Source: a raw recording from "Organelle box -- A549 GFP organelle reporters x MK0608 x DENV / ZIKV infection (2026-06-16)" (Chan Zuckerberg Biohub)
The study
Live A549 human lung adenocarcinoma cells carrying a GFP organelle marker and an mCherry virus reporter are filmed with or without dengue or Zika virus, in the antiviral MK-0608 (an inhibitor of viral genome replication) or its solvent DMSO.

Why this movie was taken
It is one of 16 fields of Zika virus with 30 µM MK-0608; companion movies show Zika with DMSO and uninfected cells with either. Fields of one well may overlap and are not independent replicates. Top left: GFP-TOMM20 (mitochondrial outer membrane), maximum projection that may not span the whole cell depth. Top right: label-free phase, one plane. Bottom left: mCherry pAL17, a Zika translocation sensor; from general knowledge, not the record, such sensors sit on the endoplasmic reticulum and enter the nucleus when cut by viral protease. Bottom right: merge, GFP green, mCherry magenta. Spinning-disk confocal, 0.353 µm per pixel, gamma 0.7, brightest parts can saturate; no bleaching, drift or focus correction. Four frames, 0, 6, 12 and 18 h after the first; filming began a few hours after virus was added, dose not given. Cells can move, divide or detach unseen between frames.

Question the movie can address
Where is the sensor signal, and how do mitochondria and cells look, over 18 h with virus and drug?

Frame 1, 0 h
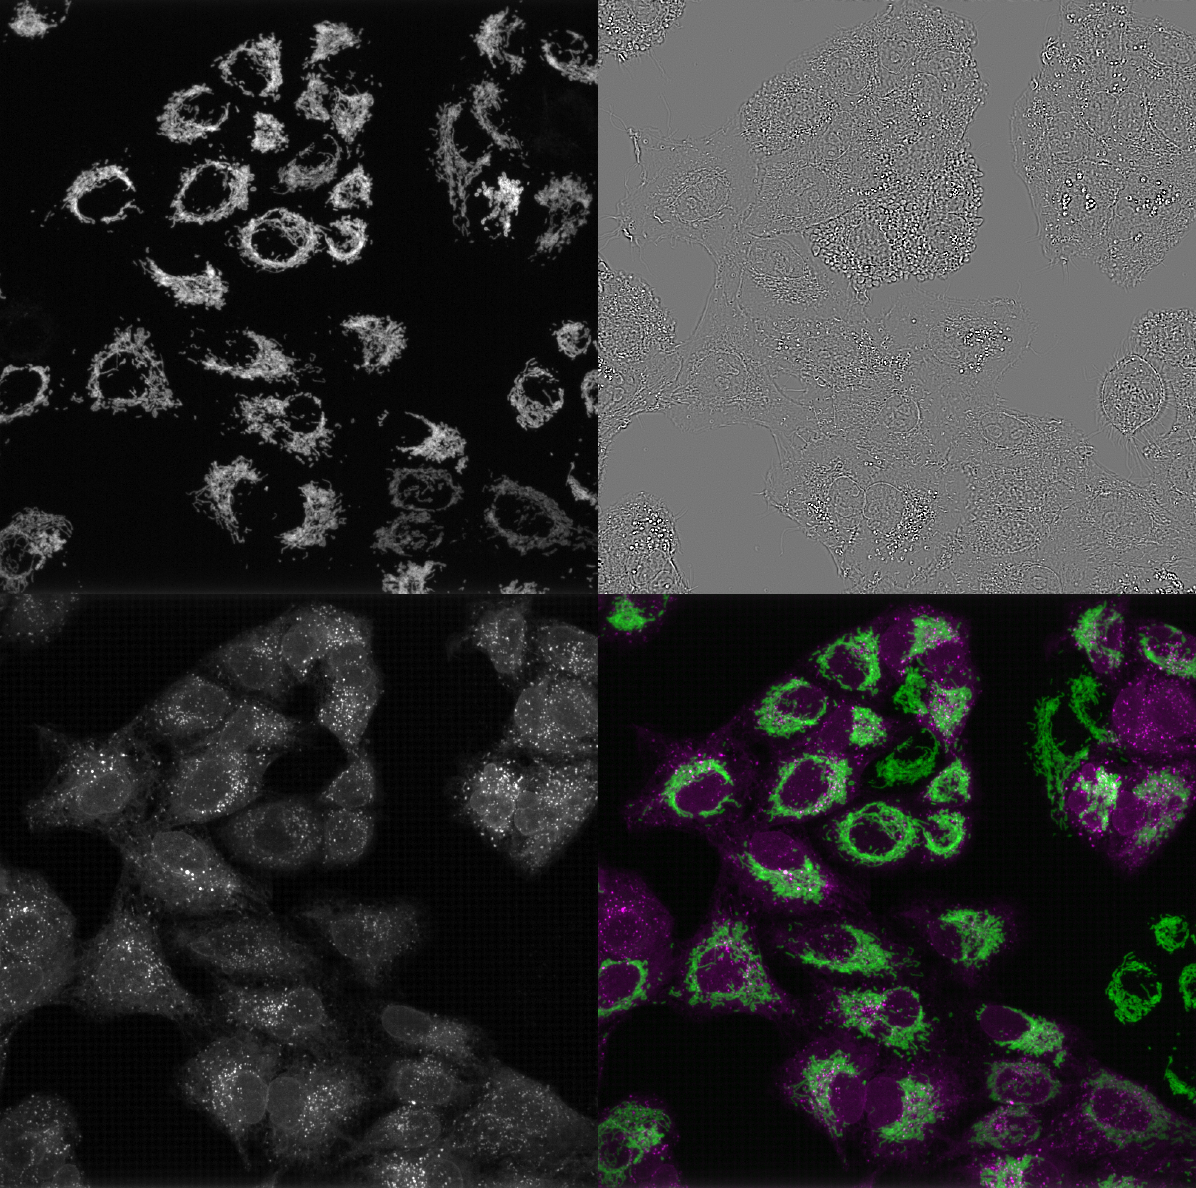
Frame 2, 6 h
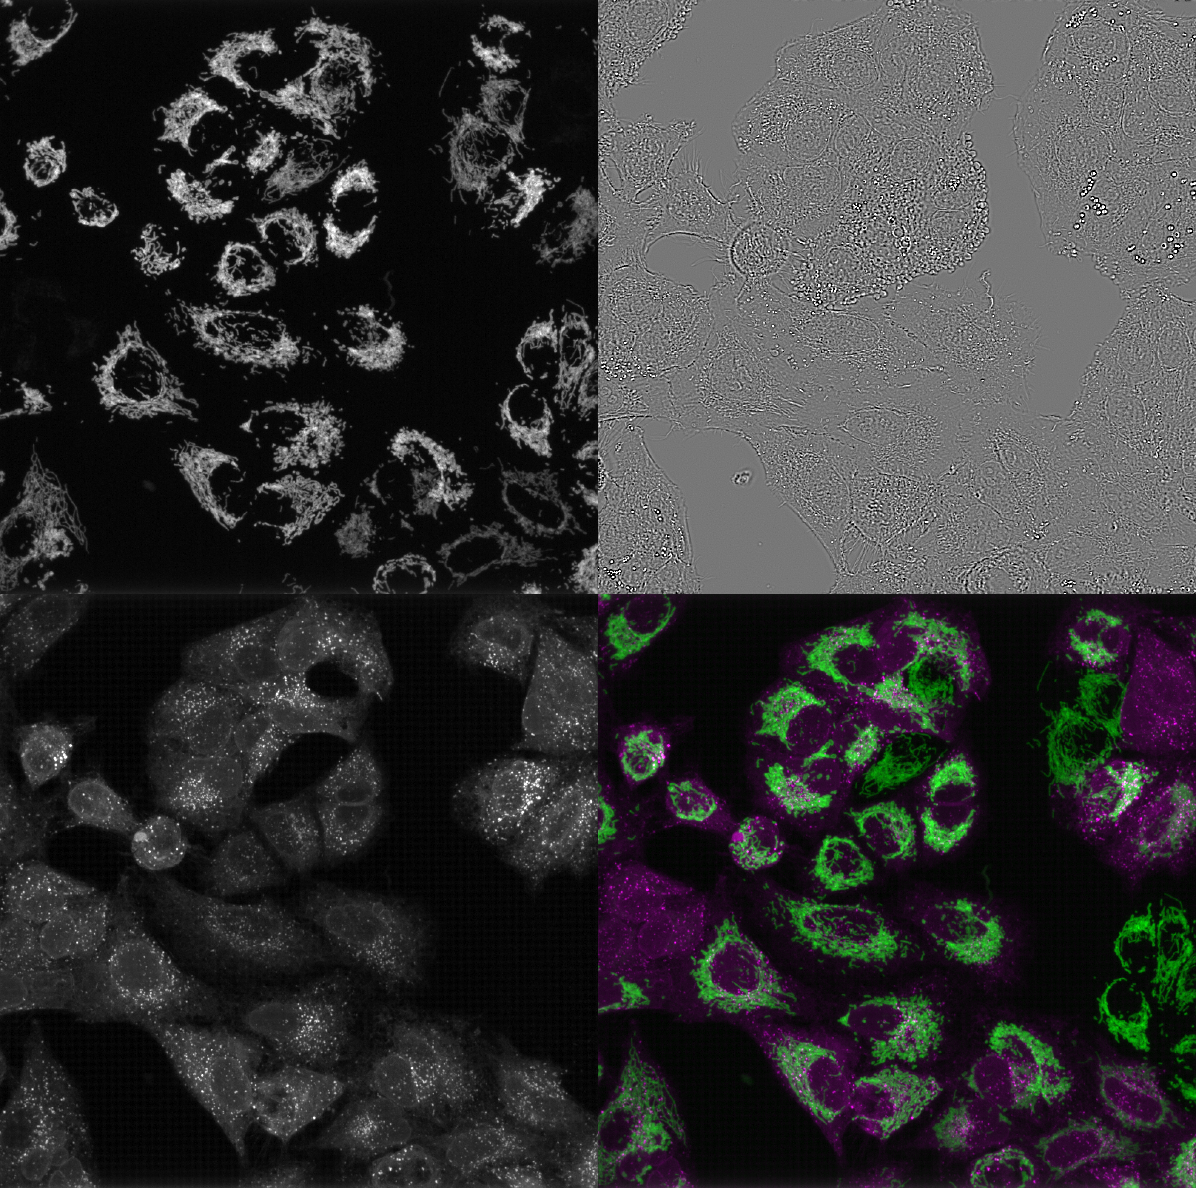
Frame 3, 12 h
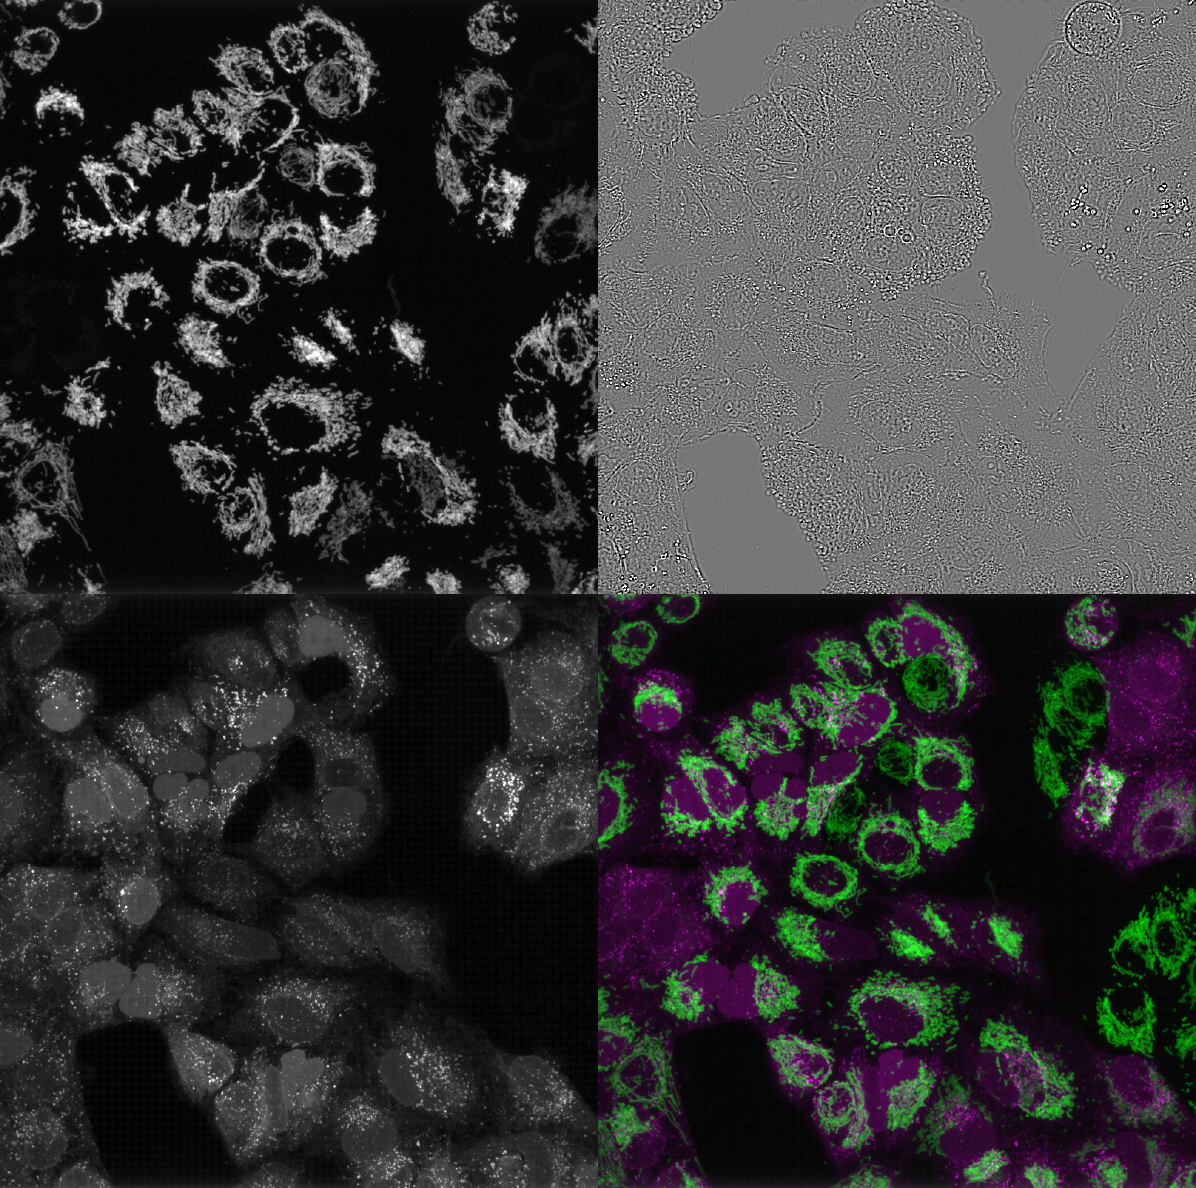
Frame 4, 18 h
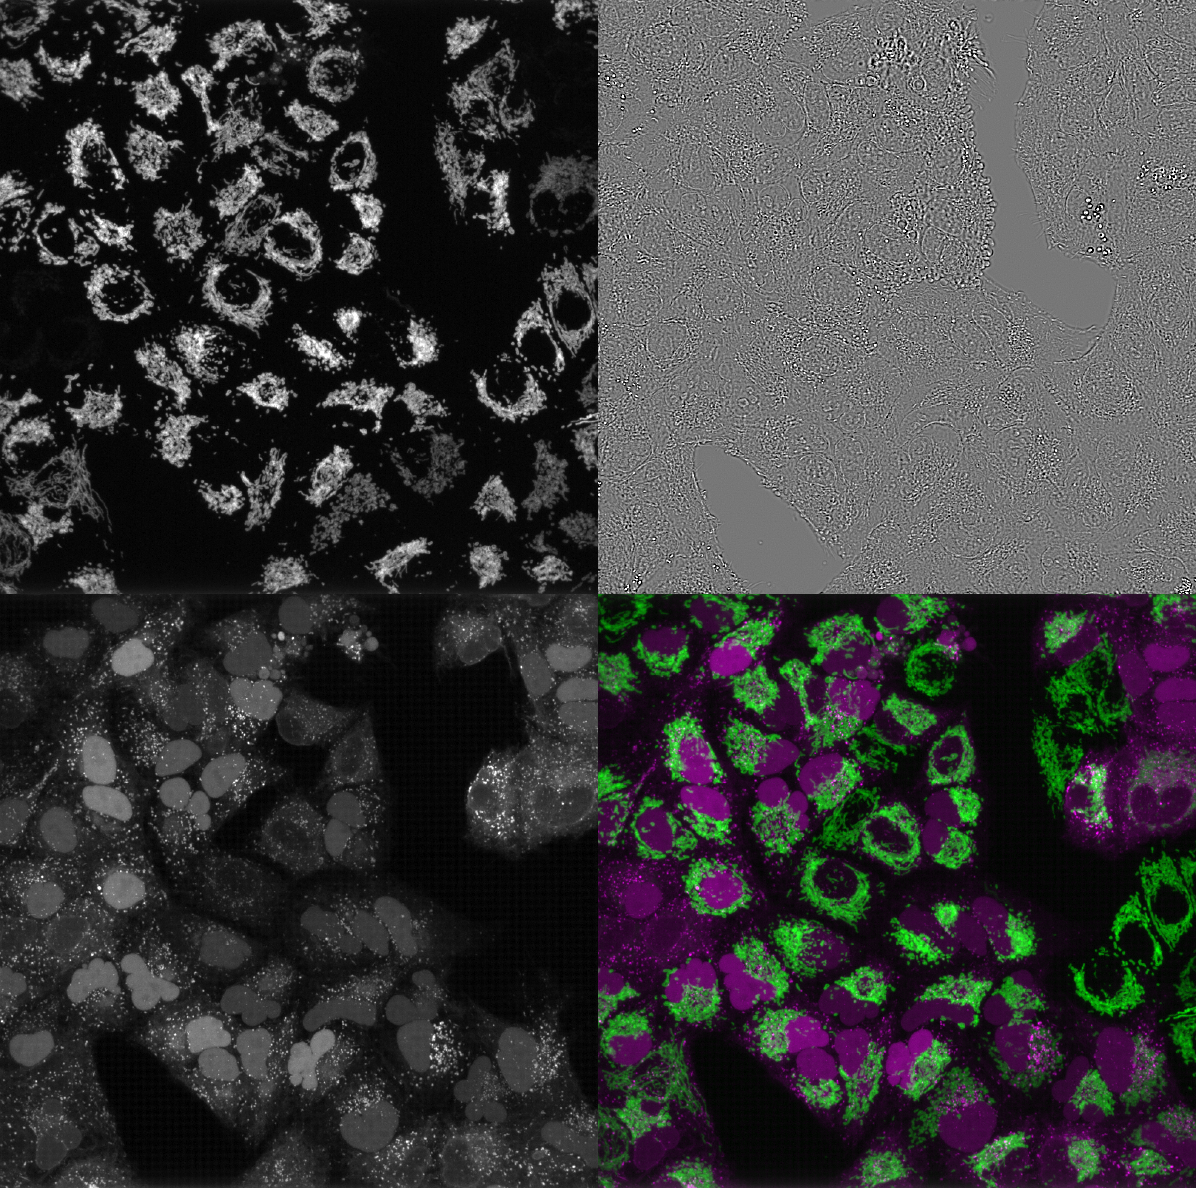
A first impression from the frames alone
The sensor is cut late but almost completely despite 30 µM MK-0608. In the frames, mCherry is mainly cytoplasmic at 6 h, fills about half of the sampled nuclei at 12 h and fills most sensor-positive nuclei at 18 h. Earlier notes report that uninfected companions keep it cytoplasmic, and that this well has about half the filled nuclei of Zika with DMSO at 12 h but similar numbers at 18 h. Inference: the drug delays the virus and does not stop it. The catch-up could mean partial inhibition, slow drug activation or declining drug. It could also be a reporter effect, because cleavage is cumulative: a little protease from residual replication could eventually empty the cytoplasm, so similar endpoints need not mean similar viral RNA.

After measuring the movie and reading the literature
Antiviral delays, but does not stop, Zika sensor
In one well of lung cells given Zika virus and 30 µM of the antiviral MK-0608, the infection sensor moved into many nuclei later than in one well without the drug, and by the last frame those nuclei were still less strongly filled.

What could not be tested comes first: each arm is one well, and there is no viral RNA, titre, re-feed or uncleavable sensor. Cause is therefore inference; timing is what was seen.

Under 30 µM MK-0608 the Zika sensor does enter nuclei, and late. In the main movie it is reticular and punctate at 0 and 6 h; flat, sharp-edged filled nuclei appear at 12 h and are the majority at 18 h. A strict detector finds 0, 0, 8 and 27. The other two drug fields give 0, 0, 3, 22 and 0, 0, 1, 18; two DMSO fields give 1, 0, 24, 34 and 0, 2, 32, 39; the uninfected, drug-treated field stays at 0. So 3 of 3 drug fields lag 2 of 2 DMSO fields at 12 h.

'Almost completely' is too strong. At hand-placed nuclei, not blinded, 40 of 55 exceed a nucleus-to-cytoplasm ratio of 2 in the main field at 18 h and 38 of 68 in D5_1, and this cut also passes 8 of 33 uninfected nuclei. At a ratio of 3, where uninfected background is 2 of 33, the main field goes from 3 of 39 to 23 of 55 between 12 and 18 h. The main field is the most advanced of its well.

Did the drug arm catch up? By number or filled area, the main field nearly matches one DMSO field at 18 h (73% against 78% above ratio 2; area 0.160 against 0.158), so the earlier notes are partly right for it. The other drug fields do not match by area (0.088, 0.098). By strength, none does: median ratio in filled nuclei is 2.8-3.2 with drug and 5.0-5.5 in DMSO. Drug at 18 h is weaker than DMSO at 12 h (3.7-4.0). A lag of about one frame interval describes this; four frames cannot give it finely.

Partial inhibition is the best explanation (about 70%). The same compound, 7DMA, reduced but did not abolish Zika replication in human liver cells at 10-90 µM, and gave 1.7 log10 reduction at 22 µM in Vero cells, although antigen was almost blocked there at 11 µM. A related sensor turns on about 8 h after dengue infection and needs active protease. A well difference is the chief rival. A cumulative sensor may explain why number converges before strength.

Saturation is negligible, and the same processing gives no detected filling in the uninfected field.

The record reports none of this. Incomplete block of Zika by this drug is known; only the hour-scale sensor delay in A549 was not found in print. Practical point: in this well, the drug arm at 18 h is not an infection-free control.

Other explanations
1. Well-to-well difference in dose, sensor level or density as main cause: about 22%. For: one well per arm; D5 fields differ among themselves. Against: 3 of 3 D5 fields lag 2 of 2 C5 fields at 12 h; but fields are not replicates, so this cannot be excluded.
2. Cumulative, saturating sensor hiding a lasting viral difference: may coexist, about 30% as a contributor. For: cleavage is irreversible, and in D5_9 number and area converge with C5_2 while strength does not, which is what a threshold readout would give. Against: the strength of filling is not saturated in drug fields at 18 h.
3. Declining drug or slow activation: about 15% as a contributor. Not testable here; partial block is enough.
4. Protease translated from incoming genomes without replication: about 5%. No filling in drug fields through 6 h of filming, then a spread over 12 h.
5. Drug or time moves the sensor without virus: <3%; B5_4 detector 0 at all times. The hand method's 24% above N/C 2 there is measurement background, 6% above 3.
6. Imaging or projection artefact: <2%.

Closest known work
Nearest: PMC6300258 (opened by passages): 7DMA at 10, 30 and 90 µM, given from inoculation, in Zika-infected Huh7 cells and stem-cell hepatocytes; dose-dependent reduction but the virus 'continued to replicate to some extent over time' (cited to its Fig 2A,B). Same drug, virus, dose and incomplete block; differs in cell type, RNA readout and days rather than hours. What is left as new is only the hour-scale, single-cell sensor delay in A549, from one well.
PMC4862633 (opened by passages): 7DMA in Vero cells, 1.7 log10 RNA reduction at 22 µM, 3.9 at >=45 µM; but antigen almost blocked at 11 µM, which is stronger inhibition than seen here. RNA synthesis starts at 10-12 h; delays disease in mice. No live sensor.
PMC9640912 (opened by passages): FlavER, ER-anchored sensor cut by flavivirus protease; translocation starts ~8 h and half maximum ~14 h in dengue; inactive protease does not move it. Same sensor logic; no MK-0608 in the passages read.
PMC4697809 (abstract only): live-cell dengue kinetics and modelling.

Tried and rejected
GFP-hole segmentation as a sensor-independent nuclear mask: overlays show many holes are not nuclei; results reported but not relied on. Loose detector settings gave up to 10 false objects per frame in uninfected B5_4 (14 before filtering), so the strict set was used. The hand N/C>2 cut was rejected as sole evidence after B5_4 gave 24%. The earlier statement that drug counts at 18 h are all at or below DMSO at 12 h was dropped: D5_9 (27) exceeds C5_2 (24). D5_3 has no hand count. Uninfected DMSO not opened (five-movie limit). No replicate well exists in the list.

